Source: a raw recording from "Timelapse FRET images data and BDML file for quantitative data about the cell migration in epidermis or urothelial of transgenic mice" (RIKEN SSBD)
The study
The authors use intravital two-photon imaging to compare cell movement in ear epidermis and bladder urothelium of anaesthetised adult mice expressing the ERK FRET sensor EKAREV. Tissue is unwounded, needle-wounded (skin) or laser-ablated (bladder); some wounded mice received the MEK inhibitor PD0325901 during imaging.

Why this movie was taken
It is the laser-wounded bladder without recorded drug, alongside wounded bladders given the inhibitor. The sensor is the cytoplasmic form, EKAREV-NES, so nuclei appear dark. Grey is the CFP channel alone, not a FRET ratio; brightness does not report ERK activity. A square about 100 µm a side was ablated between frames 1 and 2 (0-6 min, inferred from the images), so frame 1 is before the wound; its position in the field is not stated. Single panel, 154 frames about 6 min apart, 0 to 920 min (15.3 h); 512 x 512 pixels at 0.71 µm/pixel (about 364 µm across). Each frame is one optical plane, apparently picked from a z-stack; focus varies, so the layer in view and brightness can change for optical reasons. Frames are not aligned: whole-field jumps can be animal or stage motion. Lightly smoothed, fixed contrast, gamma 0.7.

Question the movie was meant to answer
Do urothelial cells around a laser wound change position or shape over the following hours, and if so when, where and in which direction?

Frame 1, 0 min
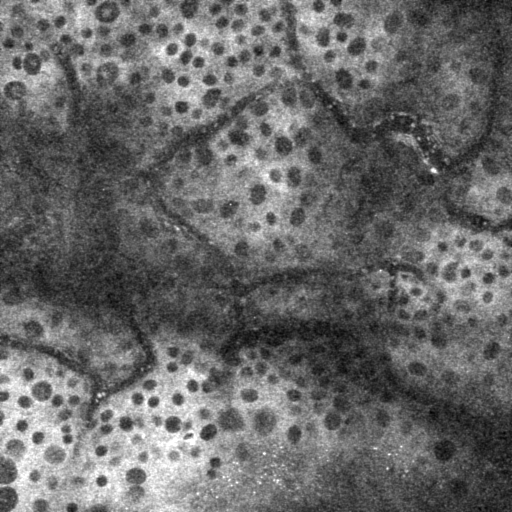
This is the urothelium, the stretchable barrier lining the bladder: small basal cells on the lamina propria, intermediate cells above them, and very large, often binucleate umbrella cells facing the urine. In the unwounded adult it normally turns over slowly, but injury can provoke division and repair. In other epithelia, wounding sends ERK activity outward through neighbouring cells, which may move toward the gap; PD0325901 blocks this pathway upstream, at MEK. This recording, without drug, tests whether urothelial cells shift or change shape after a laser opens a roughly 100 µm gap.

Here the tissue is still intact. EKAREV-NES fills the cytoplasm and is kept out of nuclei, so each dark disc marks one nucleus, while most cell borders are unresolved. Crowded nuclei under 10 µm across are probably basal or intermediate cells; scattered ones nearer 18 µm may belong to more superficial, larger cells, as the plane cuts an undulating epithelium at different depths. The winding dark bands, about 10 µm wide, enclose many nuclei each, so they are not cell outlines; they are probably suburothelial capillaries or connective tissue between folds. Dim areas are probably tissue off the epithelial plane, not damage. One frame cannot show movement, and brightness says nothing about ERK.

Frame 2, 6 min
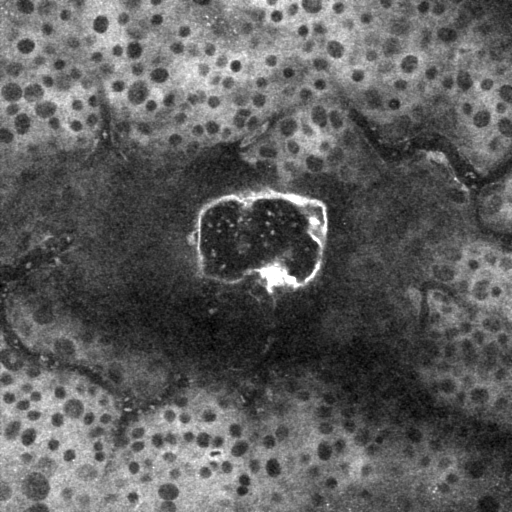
Laser ablation has destroyed a patch of urothelium and left a gap about 90 by 65 µm. The straight left edge and sharp upper-right corner follow the laser scan, not the shape of any cell. The gap takes the lower half of the central island of cells: its nuclei there are gone, while those in the upper part survive beside the wound. The intensely bright rim and clump are probably heat-coagulated, autofluorescent tissue. A contractile actin ring is unlikely, since the sensor would not mark one. The specks inside are probably debris.

Around the gap, cytoplasmic signal is low and nuclei are hard to find. Some of this tissue was already dim, so sensor leakage, bleaching, swelling and a changed focal depth all remain possible; the dark halo does not measure how many cells died. Distant nuclei mostly share one roughly 20–25 µm displacement, pointing to tissue motion. No directed migration or stretching toward the gap is evident yet.

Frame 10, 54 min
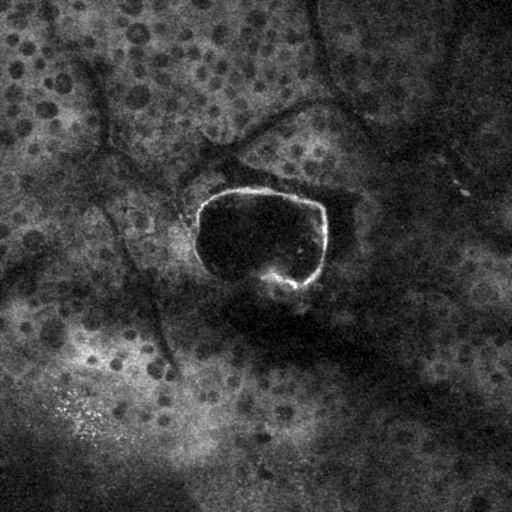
The wound has not begun to close: the gap is still about 90 by 70 µm, and no neighbouring nuclei clearly converge on it. This is not surprising within the first hour, since cells in other epithelia often need time to loosen contacts and polarise before moving. The straight left edge has rounded and the clump has shrunk, probably because coagulated material is relaxing or being shed; the specks have mostly gone.

Much of the dark halo was not dead tissue. By 12 min, cytoplasm and nuclei are visible close to the left edge, too soon for replacement by migration; a depth change, perhaps with tissue rebound, explains this better. Along the upper and right sides, a sharply bounded dark strip 15–25 µm wide separates the rim from visible epithelium and persists. It could be fluid, killed cells or retracted tissue. Bright streaks left of the gap fade, and could be damaged cells or matrix.

Changing depth also reveals new dark bands, so these are not new growth.

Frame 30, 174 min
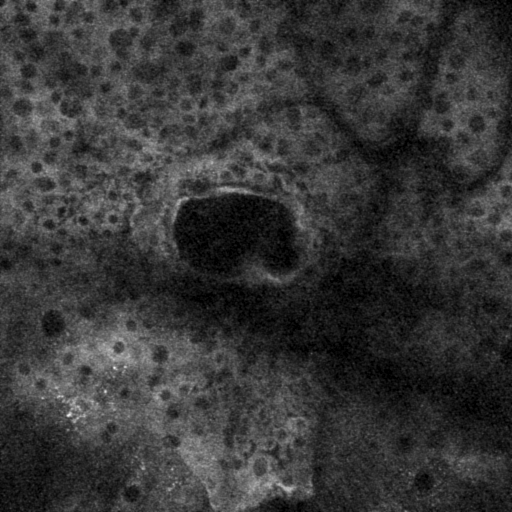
The surviving urothelium has begun sliding toward the wound from every side, although the gap itself does not shrink and is still about 90 by 65 µm. Inward movement is weak until about 80 min, reaches roughly 10 µm/h above, below and to the right by about 110 min, and about 15–20 µm/h by 174 min; it is slowest on the left. A large nucleus left of and below the gap gains about 15 µm on it. The gap and the winding dark bands keep nearly the same spacing, so cells are probably moving over a more stationary base; drift or contraction of the whole bladder wall would not produce this.

The dark strip along the rim's upper and right sides narrows by 72 min and is largely filled by 96–114 min, with nuclei and cytoplasm near the rim by 174 min. This coincides with the start of inward movement, so advancing neighbours probably fill it. A shift in depth could contribute, since the rim dims and nearby dark bands come and go over the same period. The coagulated rim may hold the gap open meanwhile. Just below the gap, the tissue stays too dark to follow.

Farther below, a sharp-edged patch with ring-like outlines appears by 72 min, possibly a damaged umbrella cell.

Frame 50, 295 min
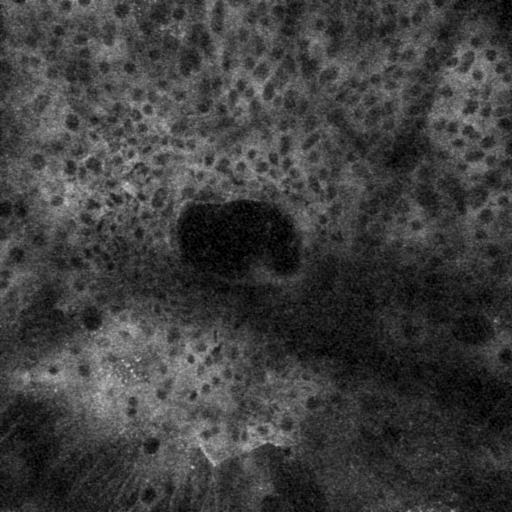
The urothelium is converging on the wound at its fastest, from all sides. Nuclei more than about 50 µm from the gap approach at roughly 14–20 µm/h above, below and to the left, and slightly faster on the right; trackable large nuclei left of and below the gap each shift about 30 µm over two hours. The gap's outline and the band junction hold nearly still until the bands fade near the end, so the epithelium is probably sliding over a more stationary base.

The gap has still barely shrunk (about 87 by 57 µm). Arriving cells may be crowding around the coagulated rim, or closing over it in another plane: visible nuclei next to the gap become smaller and about twice as numerous, which fits crowding, but a deeper layer coming into view would do the same. A larger share of them is elongated, and some above the gap point toward it, though many do not yet.

The sharp-edged patch farther below moves about 30 µm toward the wound with a nearby nucleus. Many small nuclei lie within it, so it may be a multicellular piece of epithelium, or one umbrella cell seen with the cells beneath it. Fine streaks appear beside it by about 204 min, many pointing toward the wound; they may be folds in the superficial surface. Whether ERK drives this movement cannot be read from CFP.

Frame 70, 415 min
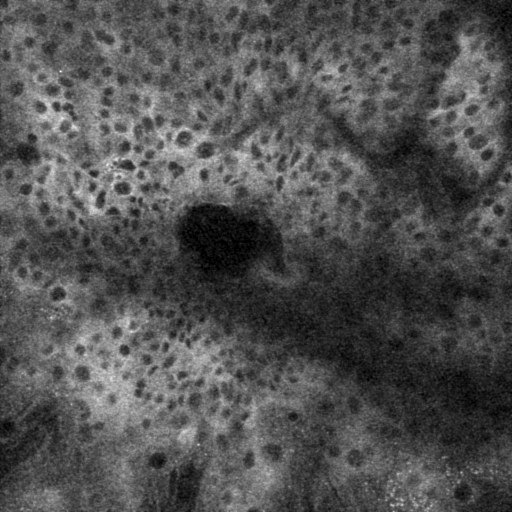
The surviving urothelium keeps sliding toward the wound but is slowing, just as the gap starts to close. Nuclei on the right and above still approach at about 14–19 µm/h early in this interval and 12–14 µm/h by its end, while those to the left and below fall from about 10 to 7 µm/h. Some large nuclei well below or far to the left are faster than this average, so the sheet does not move uniformly.

Closure is lopsided. The left edge barely moves, but the right margin recedes from about 319 min, narrowing the gap across its middle from about 81 to 68 µm, and the right third fills with faint signal. This is probably tissue creeping in or over from that side, although no nuclei are visible there and a tilted focal plane could contribute. Convergence peaked before the gap shrank, so early arrivals mainly crowded around the wound rather than covering it.

Above the gap, many elongated nuclei point roughly toward it. Because tissue behind still moves in faster than tissue nearer the gap, these cells are probably squeezed from the sides as the sheet converges, rather than simply pulled long. The crisper, larger nuclei to the upper left, appearing around 355 min, more likely belong to another layer than to swelling cells. The sharp-edged patch has lost its border, perhaps for the same reason.

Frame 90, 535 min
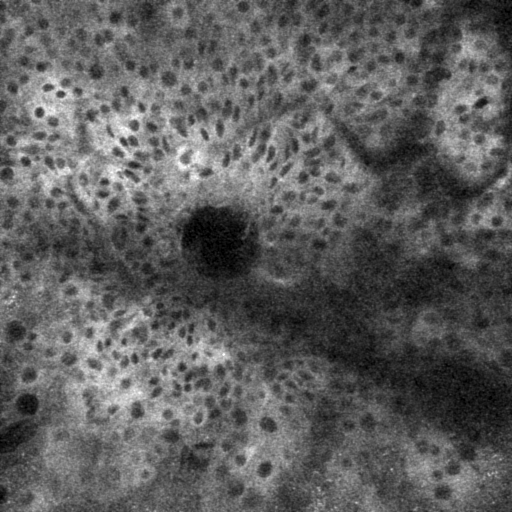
The gap is closing steadily, still from the right: its right margin retreats at about 10 µm/h while the left edge holds, leaving a rounder gap of about 55 by 50 µm. A bright crescent that bordered the lower right corner stays put and now lies within tissue. Faint nuclei between it and the new margin suggest that cells, not just fluid or debris, have entered.

The sheet's own inflow keeps fading, from about 10 µm/h on the right and above to about 8, and from about 5 to 3–5 µm/h on the left and below. A few large nuclei still do better: one above the gap approaches by about 14 µm, and one far to the lower left by about 20 µm. Nuclei above and to the upper left fan around the gap like spokes; more than half of those near the wound are now clearly elongated, mostly pointing at it, against about a third farther away. Surviving cells are probably shaped by converging on the wound. The nucleus-free collar above the gap could be broad leading cytoplasm or coagulated residue.

Smaller nuclei replace the large ones at the upper left as dark bands sharpen, supporting a change of layer. One bright cell just above and left of the gap has a shrinking nucleus whose outline breaks up at 517 min but is seen again by 529–535 min, so defocus explains part of this; a dying cell is possible.

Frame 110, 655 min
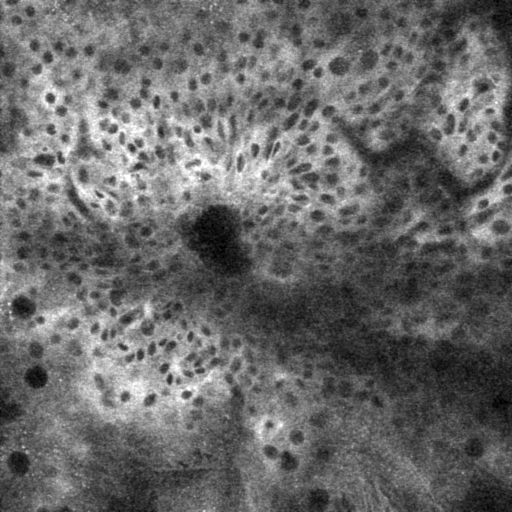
The wound keeps closing, now from both sides: the gap has become an oblique oval of about 50 by 37 µm. Its upper right margin recedes another 10 µm or so, more slowly than before. The lower left edge, until now nearly fixed, also moves inward, and faint signal partly fills the upper left corner. Small nuclei now lie right at the upper right margin, stronger evidence that cells, not only fluid or residue, occupy the reclaimed area.

The supply of tissue has become one-sided. Epithelium below and to the lower left still gains roughly 10 µm on the gap, and three large nuclei there each advance about 20 µm, mostly upward. Tissue on the left and right gains only about 3–4 µm, and tissue above hardly any, so convergence from all sides is nearly over. The large nuclei lie farther out than the slower small ones; nuclei at similar distances move alike whatever their size, so this is no sign of one layer sliding over another. Nuclei above the gap remain stretched in a fan, with streaked cytoplasm between them, so the shape persists after their approach has almost stopped.

Dark bands sharpen around 595–613 min, then partly fade in place, fitting focus changes over a comparatively stationary base.

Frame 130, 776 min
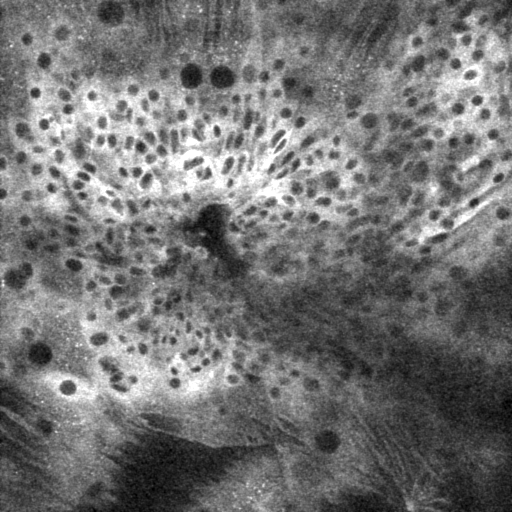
The wound is narrowing into a slit: its sides draw together while its length stays near 50 µm, leaving a gap only about 15–25 µm wide. The lower left side now leads, advancing some 15 µm, while the upper right creeps in by less, with small nuclei still lining it. Rounded bright lumps appear along the left margin from about 698 min; they could be protruding cell fronts, blebbing cells or residue.

The epithelium no longer converges on the gap but slides past it as a sheet, mostly upward and to the right. Large nuclei to the lower left gain 10–15 µm, and a sharp cell or tissue border below rises by a similar amount, yet tissue above the gap moves away from it by about 10 µm, and tissue on the right also recedes. The small-nucleus patch between the lower-left nuclei and the gap barely moves, and one large nucleus farther below travels mainly sideways. The slit therefore narrows through local change at its margins more than through fresh supply from a distance. Tissue drawn away above a fixed gap would also help keep the fan of nuclei stretched.

Depth also changes: a close pair of equally large nuclei, probably a binucleate umbrella cell, appears above, and the dark bands fade. Fine streaks in this layer, many pointing roughly toward the wound, may be tension folds or filament bundles.

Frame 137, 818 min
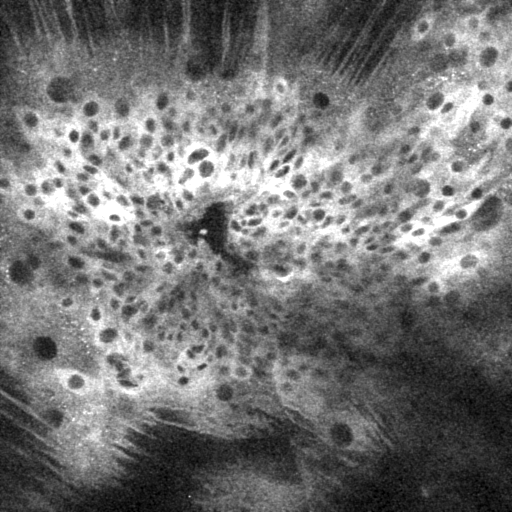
The wound keeps narrowing at its lower end. The neck where the upper pocket meets the lower arm of the slit thins to about 8–10 µm, while the dark foot of the arm persists and the pocket stays about 25 µm wide. Small nuclei still line the pocket's right margin. Specks inside it are probably shed residue.

This narrowing is not fed by convergence from a distance. Nuclei on every side, small and large, share a shift of roughly 4–7 µm up and to the right while the gap moves only 1–2 µm. The lower-left epithelium therefore comes slightly nearer, but tissue above and to the right moves away by about as much. This looks like the same sideways slide of the sheet past the wound, or tissue motion, so cells at the margins must account for the closing neck. The large nucleus farther below again travels mainly sideways, by about 11 µm.

Streaks now spread across the tissue above, just beyond the fading binucleate cell, which does not approach the gap. They are probably wrinkles where the plane grazes the umbrella-cell surface. Most point toward the wound, as tension would predict, but those at the lower left run across that direction. Newly visible large nuclei and clearer tissue to the right fit a depth change.

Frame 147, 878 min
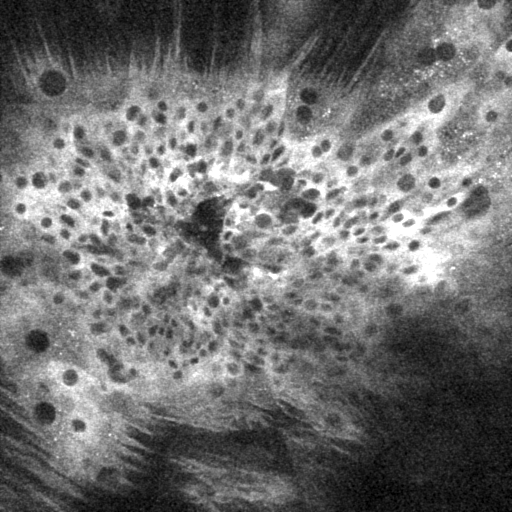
The wound's lower arm is pinched to a narrow neck but not clearly sealed, and its upper pocket has not shrunk. A thin dark neck briefly looks cut at 836 min, is continuous again at 848–866 min, and at 878 min leads to a small dark body with tissue beyond it. The pocket stays about 25–30 µm wide and has lost its bright speck, probably shed residue.

Tissue supply is weak and uneven. Nuclei to the left and lower left, and the streaks above, share a shift of about 7 µm up and left, which looks like whole-tissue motion, so the lower-left epithelium does not clearly advance. Several nuclei on the right gain roughly 5 µm on the gap beyond this, and many remain elongated toward it.

From 848 min, irregular dark bodies appear 40–50 µm right of the gap, and by 878 min they form clusters 20–35 µm wide; a smaller ragged cluster lies left of the gap. They exceed ordinary nuclei, so fluid-filled spaces, dying cells that have lost sensor, or unlabelled cells are possible; a depth change may have exposed them. New close pairs of large nuclei above are probably binucleate umbrella cells.

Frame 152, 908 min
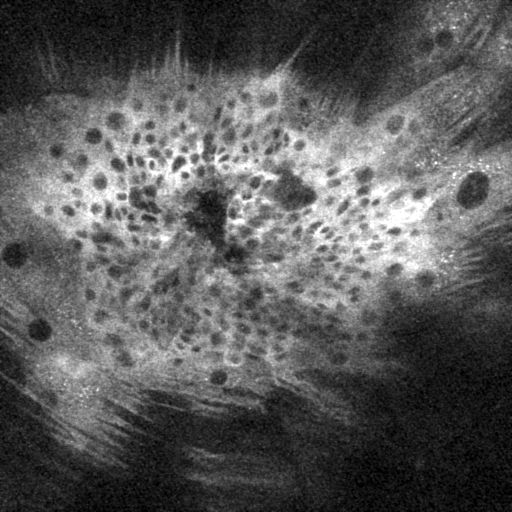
Closure has nearly stalled: the pocket remains about 28 µm wide and 40 µm long, and its margin looks more ragged. A dark body at its lower tip still almost joins it, so the lower arm is not clearly sealed.

The epithelium mostly shifts together, about 7–8 µm upward, the gap included. Beyond that, large nuclei on the left and right each approach by only 1–2 µm, near the measurement limit, so cell supply is at most slow. New streaks in the tissue to the right mostly point toward the wound, supporting radial tension in the superficial layer, although they come and go with depth.

The dark clusters right of the gap now appear as one smooth body about 30 µm across. It looks merged in planes rich in surface streaks and lobed in planes rich in small nuclei, so focus explains part of this. A fluid-filled space or second breach is plausible; an unlabelled or dying cell remains possible.

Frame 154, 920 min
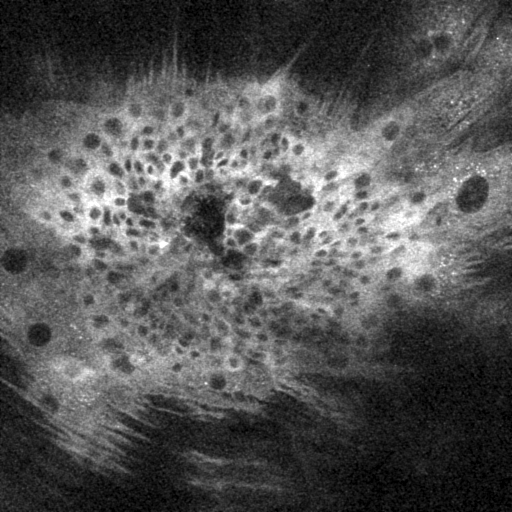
The wound ends the recording smaller but still open in this plane. Its pocket remains about 30 by 40 µm, and a narrow dark neck joins the body at its lower tip. Large nuclei on both sides and the gap share a 3–4 µm downward shift, which is tissue or stage motion; no further convergence is measurable in these 12 minutes.

Cells with bright borders and dark centres now resolve more clearly along the pocket's lower right margin, strengthening the case that cells occupy reclaimed ground. The dark body farther right turns lobed again and is paler than the gap, making a second full-depth breach less likely; a smaller, similar patch lies left of the gap. Fluid spaces or dying cells remain possible.

Overall, urothelial cells moved inward from all sides beginning at about 80–110 min, fastest at about 3–5 h, and hardly at all as a sheet after about 11 h, while many nuclei near the wound became elongated toward it. This fits collective sliding over a more stationary base, but does not show whether ERK drives it.

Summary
The urothelium is a layered, stretchable barrier that can repair a gap by moving surviving cells into it. Here the laser killed a patch between 0 and 6 min, leaving a gap of about 90 by 65 µm with a probably heat-coagulated rim. For about the first hour cells around it hardly moved. From about 80–110 min nuclei on all sides began sliding toward the wound, reaching roughly 15–20 µm/h by about 3 h, while the gap and the underlying bands stayed nearly still; a dark strip beside the rim filled as this began. The inflow then faded steadily: 7–14 µm/h at about 6–7 h, a few µm/h by 9–10 h, and no net convergence after about 11 h. The gap itself began closing only at about 300–320 min, first from the right and later also from the lower left, reaching about 55 by 50 µm at 535 min and a narrow slit by 776 min. Late in closure the epithelium mostly slid past the wound, up and to the right, rather than converging. Closure nearly stalled, and a pocket of about 30 by 40 µm remained open in this plane at 920 min.

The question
Largely answered. Urothelial cells do change position: after a delay of a little over an hour they converge from every side, fastest at about 3–5 h, and almost stop as a sheet by about 11 h. Shape changes too, as far as nuclei show it: near the wound, clearly elongated nuclei rise from about a third to more than half, and from about 5 h they increasingly point toward the gap, most strongly from about 7.5 h; farther away only about a third are elongated for most of the recording. The outline shrinks unevenly and stays open at 920 min. Cell shape is only inferred from nuclei, since borders are mostly unresolved. Changing depth and tissue drift limit individual tracks, and the elongated nuclei could partly belong to a newly exposed layer. This movie alone cannot test ERK's role.

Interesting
1. Inflow and closure are out of step. Cells converged fastest while the gap kept its size, and the gap shrank while inflow faded. Early arrivals may crowd or stack around a stiff coagulated rim, which later gives way. Confidence is high that the timing differs, and low to moderate for the cause; full z-stacks with a membrane label, counting cells and layers around the rim, would test it.

2. Fine streaks, seen below the wound from about 204 min, spread around it from about 776 min; many, but not those at the lower left, point toward it. They could be tension wrinkles in the umbrella-cell surface, or filament bundles. Confidence is moderate that they are surface features and low that they report tension; a membrane or actin label and laser cuts across them, measuring recoil, would help.

3. Dark bodies larger than ordinary nuclei appear right of the gap from 848 min, merging and lobing with depth by 920 min, with a smaller cluster to the left. They could be fluid spaces, dying cells or unlabelled infiltrating leukocytes. Confidence in any one is low; a luminal dye, a death marker and a leukocyte reporter could separate them.

